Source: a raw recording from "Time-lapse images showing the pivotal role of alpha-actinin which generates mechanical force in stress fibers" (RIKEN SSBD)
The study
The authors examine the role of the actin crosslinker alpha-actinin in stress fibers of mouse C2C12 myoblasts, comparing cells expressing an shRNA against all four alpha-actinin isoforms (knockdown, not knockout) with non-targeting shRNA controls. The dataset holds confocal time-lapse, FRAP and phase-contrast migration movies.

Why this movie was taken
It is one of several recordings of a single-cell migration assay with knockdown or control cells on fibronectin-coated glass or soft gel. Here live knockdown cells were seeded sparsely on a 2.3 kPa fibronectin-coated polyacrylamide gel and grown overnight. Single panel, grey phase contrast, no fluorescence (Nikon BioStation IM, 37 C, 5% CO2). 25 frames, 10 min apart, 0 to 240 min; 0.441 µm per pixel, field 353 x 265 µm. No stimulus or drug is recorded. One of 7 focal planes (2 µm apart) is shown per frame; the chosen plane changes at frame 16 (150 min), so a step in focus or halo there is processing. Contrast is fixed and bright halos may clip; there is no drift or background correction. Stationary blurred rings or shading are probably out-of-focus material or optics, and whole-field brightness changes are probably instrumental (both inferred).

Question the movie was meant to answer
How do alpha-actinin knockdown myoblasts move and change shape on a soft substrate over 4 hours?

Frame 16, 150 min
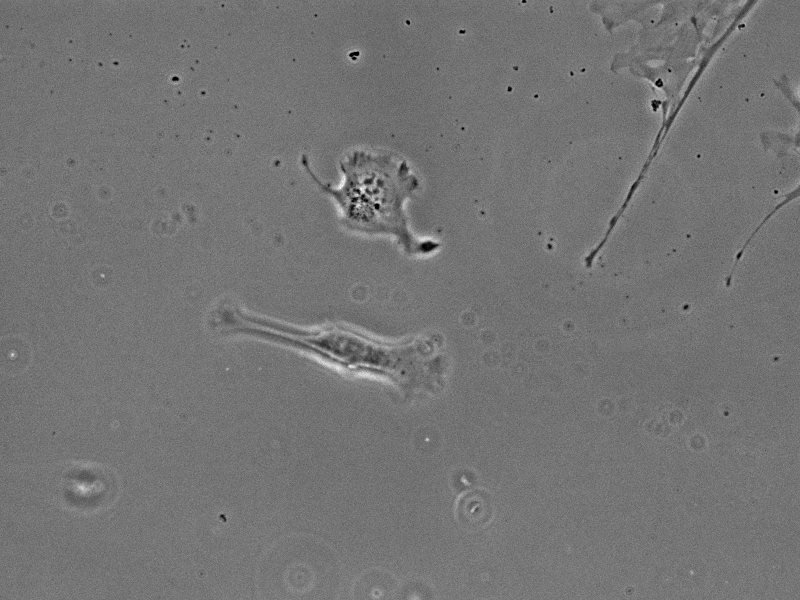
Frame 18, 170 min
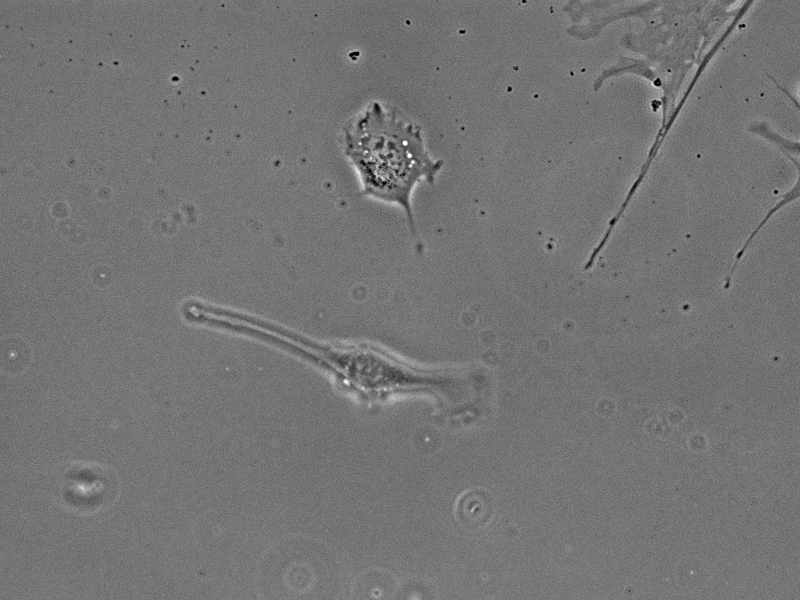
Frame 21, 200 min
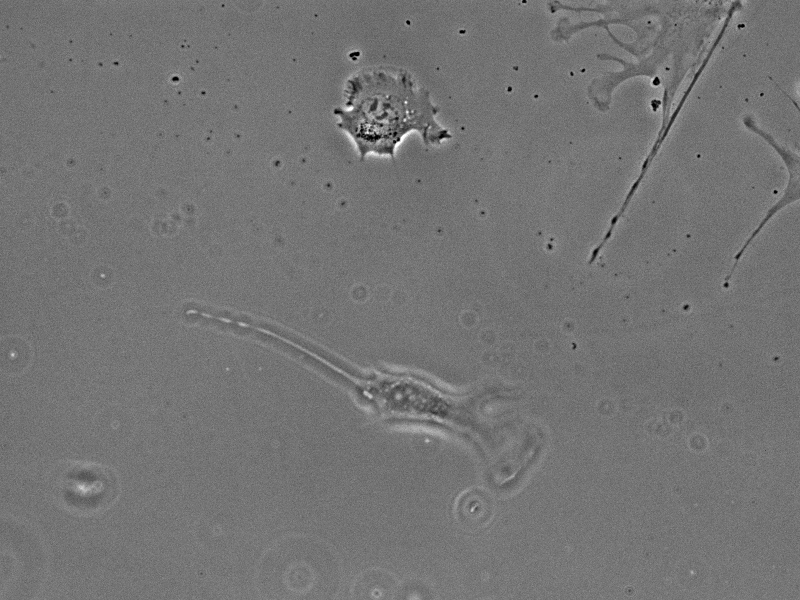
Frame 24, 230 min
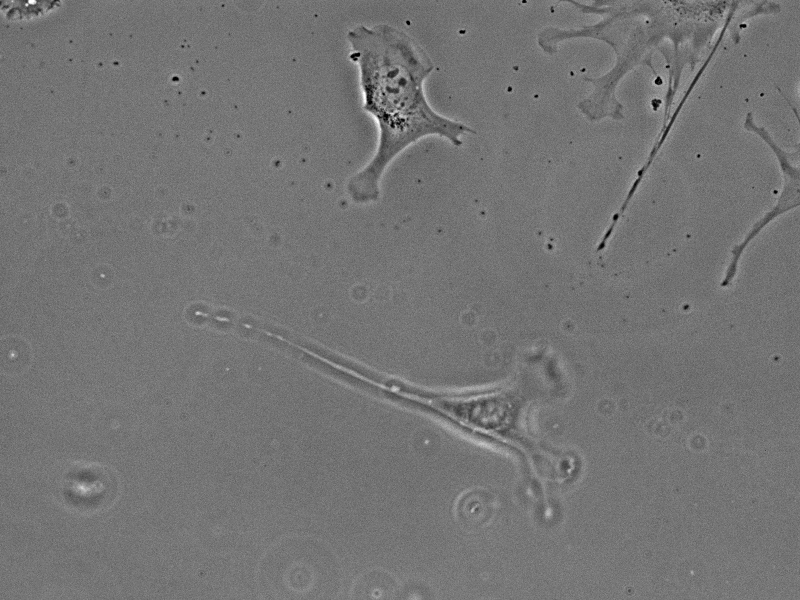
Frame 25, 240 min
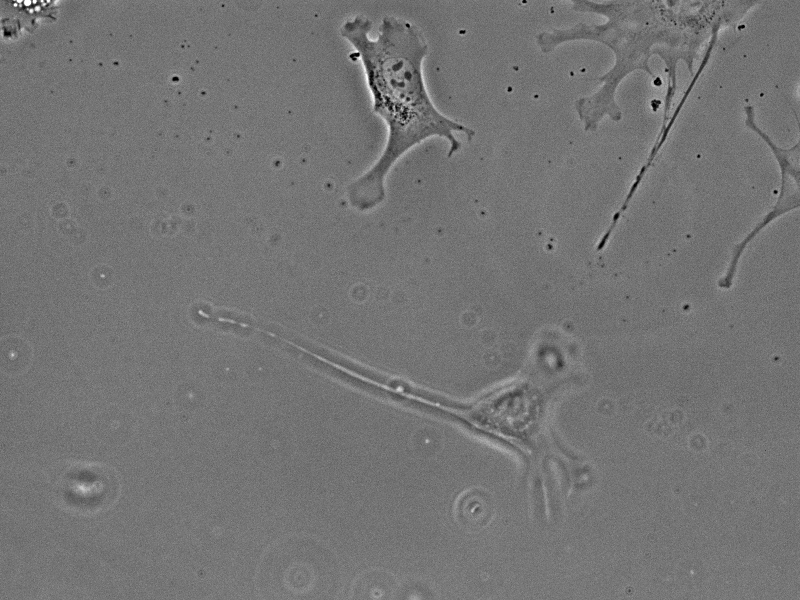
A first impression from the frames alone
A swelling left behind on the tail suggests the tail lengthens mainly next to the body, not by even stretching. Seen: from about 180-190 min a bright spot and a rounded knob sit at the rear of the body, close to a short flank process that then withdraws. From 200 to 240 min the knob stays on the tail and shifts only about 13 µm cellward, while the nucleus advances about 44 µm (rough readings). The stretch from tail tip to knob lengthens by only about 8 µm, but the stretch from knob to nucleus lengthens by about 30 µm. The notes call this tail stretching and do not mention the knob. Inference: if the knob is fixed to the tail cortex, new tail is being drawn out of the retreating body edge while the older tail barely deforms. This would explain how the body reaches about 1.2 µm/min while the tip hardly slips: the cell need not load the whole old tail. The knob could be the collapsed flank process, a trapped cytoplasmic packet or vesicle, or inherited bridge material. Its slow cellward motion could also be transport along the tail.

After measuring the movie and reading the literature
One cell's tail lengthened mainly beside its body
In one crawling muscle-precursor cell, most late lengthening of the tail happened between a knob left on the tail and the cell body, but a mark on a control cell's tail did the opposite, so this describes one tail and is not a rule.

A crawling cell that fails to release its rear trails a tail. Does the tail stretch evenly, or is it paid out from the body? A knob left on one tail lets us look, in one cell.

The decisive tests cannot be run here: an in-focus stack, bleached cortical marks, force. The small-bead test was tried and is unreadable because beads re-form every 10 min. The one control mark contradicts the idea.

What is seen: from 200 to 240 min the knob moves 14.0 µm cellward and the nucleus 48.2 µm. Tip to knob grows from 86.7 to 94.5 µm, knob to nucleus from 17.0 to 51.9 µm; even stretching predicts 122 µm for the first. A narrow neck about 24 µm long appears beyond the knob. Drift is at most 0.1 px. The frames are single, defocused planes, which could create a few µm of error but not this split.

What goes against a simple reading: the knob sits on the body flank until about 200-210 min, while tip-knob path grew from 76 to 91 µm. Its core is visible before the flank process withdraws, and it changes side of the tail. A second speck is mixed: from 220 to 230 min growth is between knob and speck, and only afterwards on the body side.

Other movies split 1 to 1. In knockdown 0204_7 a side branch stays behind: tip-branch 203.0 to 194.1 µm, branch-nucleus 42.1 to 102.6 µm. But the branch is stuck to the gel for most of this, and later old tail beside it thins by 31%. In control 0204_7, frames 1-6, a side spot moves with the body: tip-spot 44.6 to 61.6 µm, spot-nucleus 62.5-64.9 µm. That tail lengthens distally or the spot slides. Three movies, viewed in part, gave no mark.

Likeliest for this one tail (0.6, inferred): the body moves out of its tapered rear and the taper becomes new tail. Untested: the cause, whether the knob is fixed to the cortex, any sparing of load on the old tail, and any link to alpha-actinin.

The record says nothing of this; the primary paper was not available. The nearest paper opened, PMC9950420, shows swellings on retraction fibres. What remains new is the length bookkeeping around one knob, modest without more marks in both genotypes.

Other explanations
1. Knob slides or is transported along a tail that deforms differently. For: it moves 14 µm, changes side of the tail, and swellings in these tails re-form within 10 min. Against: after 210 min tip-knob changes only 3 µm; even stretching would need about 28 µm of slip toward the tip in 40 min. About 0.25.

2. Identity of the knob as collapsed flank process or trapped packet. For: the flank process shrinks beside the bright core at 190-200 min. Against it being only the process: core present by 160-170 min. A mixed origin is possible; this does not exclude the best explanation. A migrasome cannot be called without a marker.

3. Inherited bridge or bleb remnant. Beaded remnants of the old tail lie near the front at 100-140 min but cannot be followed across the plane change. Cannot tell.

4. Focus or plane artefact. About 0.03: one focal setting, no drift.

5. Genotype difference (knockdown tails grow at the body, control tails distally). 1 free knockdown mark, 1 anchored knockdown mark, 1 control mark; too few. About 0.08.

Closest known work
PMC9950420 (opened, passages) is the nearest paper opened: membrane swellings form on retraction fibres of migrating cells and mature into migrasomes. Same: swellings on a thin process behind a moving cell. Different: this knob starts on the body flank and has no label. What is left as new is only the length bookkeeping on either side of the knob, in one cell.
PMC11347286 (opened, passages): C2C12 alpha-actinin knockdown, stress-fibre mechanics, traction. Different: no tail marks.
PMC3522597 (not opened, abstract): CD82-expressing cells have elongated tails and deficient retraction. Different: no strain mapping in the abstract.
PMC4547500 (not opened, abstract): axon stretch growth. Different cell, applied stretch.
PMC3523968 (not opened, abstract): viscoelastic motility model with the tail first attached and then detaching. Different: theory.

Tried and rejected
Small tail beads as marks: they change number and position every 10 min, so the reader's refutation test cannot be run. Knockdown 0204_7 tail after frame 16: bulges re-form, no lasting mark. Halo width gives the neck only coarsely. Searches for tail elongation, towing marks and fibre growth found no direct match. An earlier draft said the control spot-nucleus distance stayed at 62.5-62.7 µm; the full range is 62.5-64.9 µm.

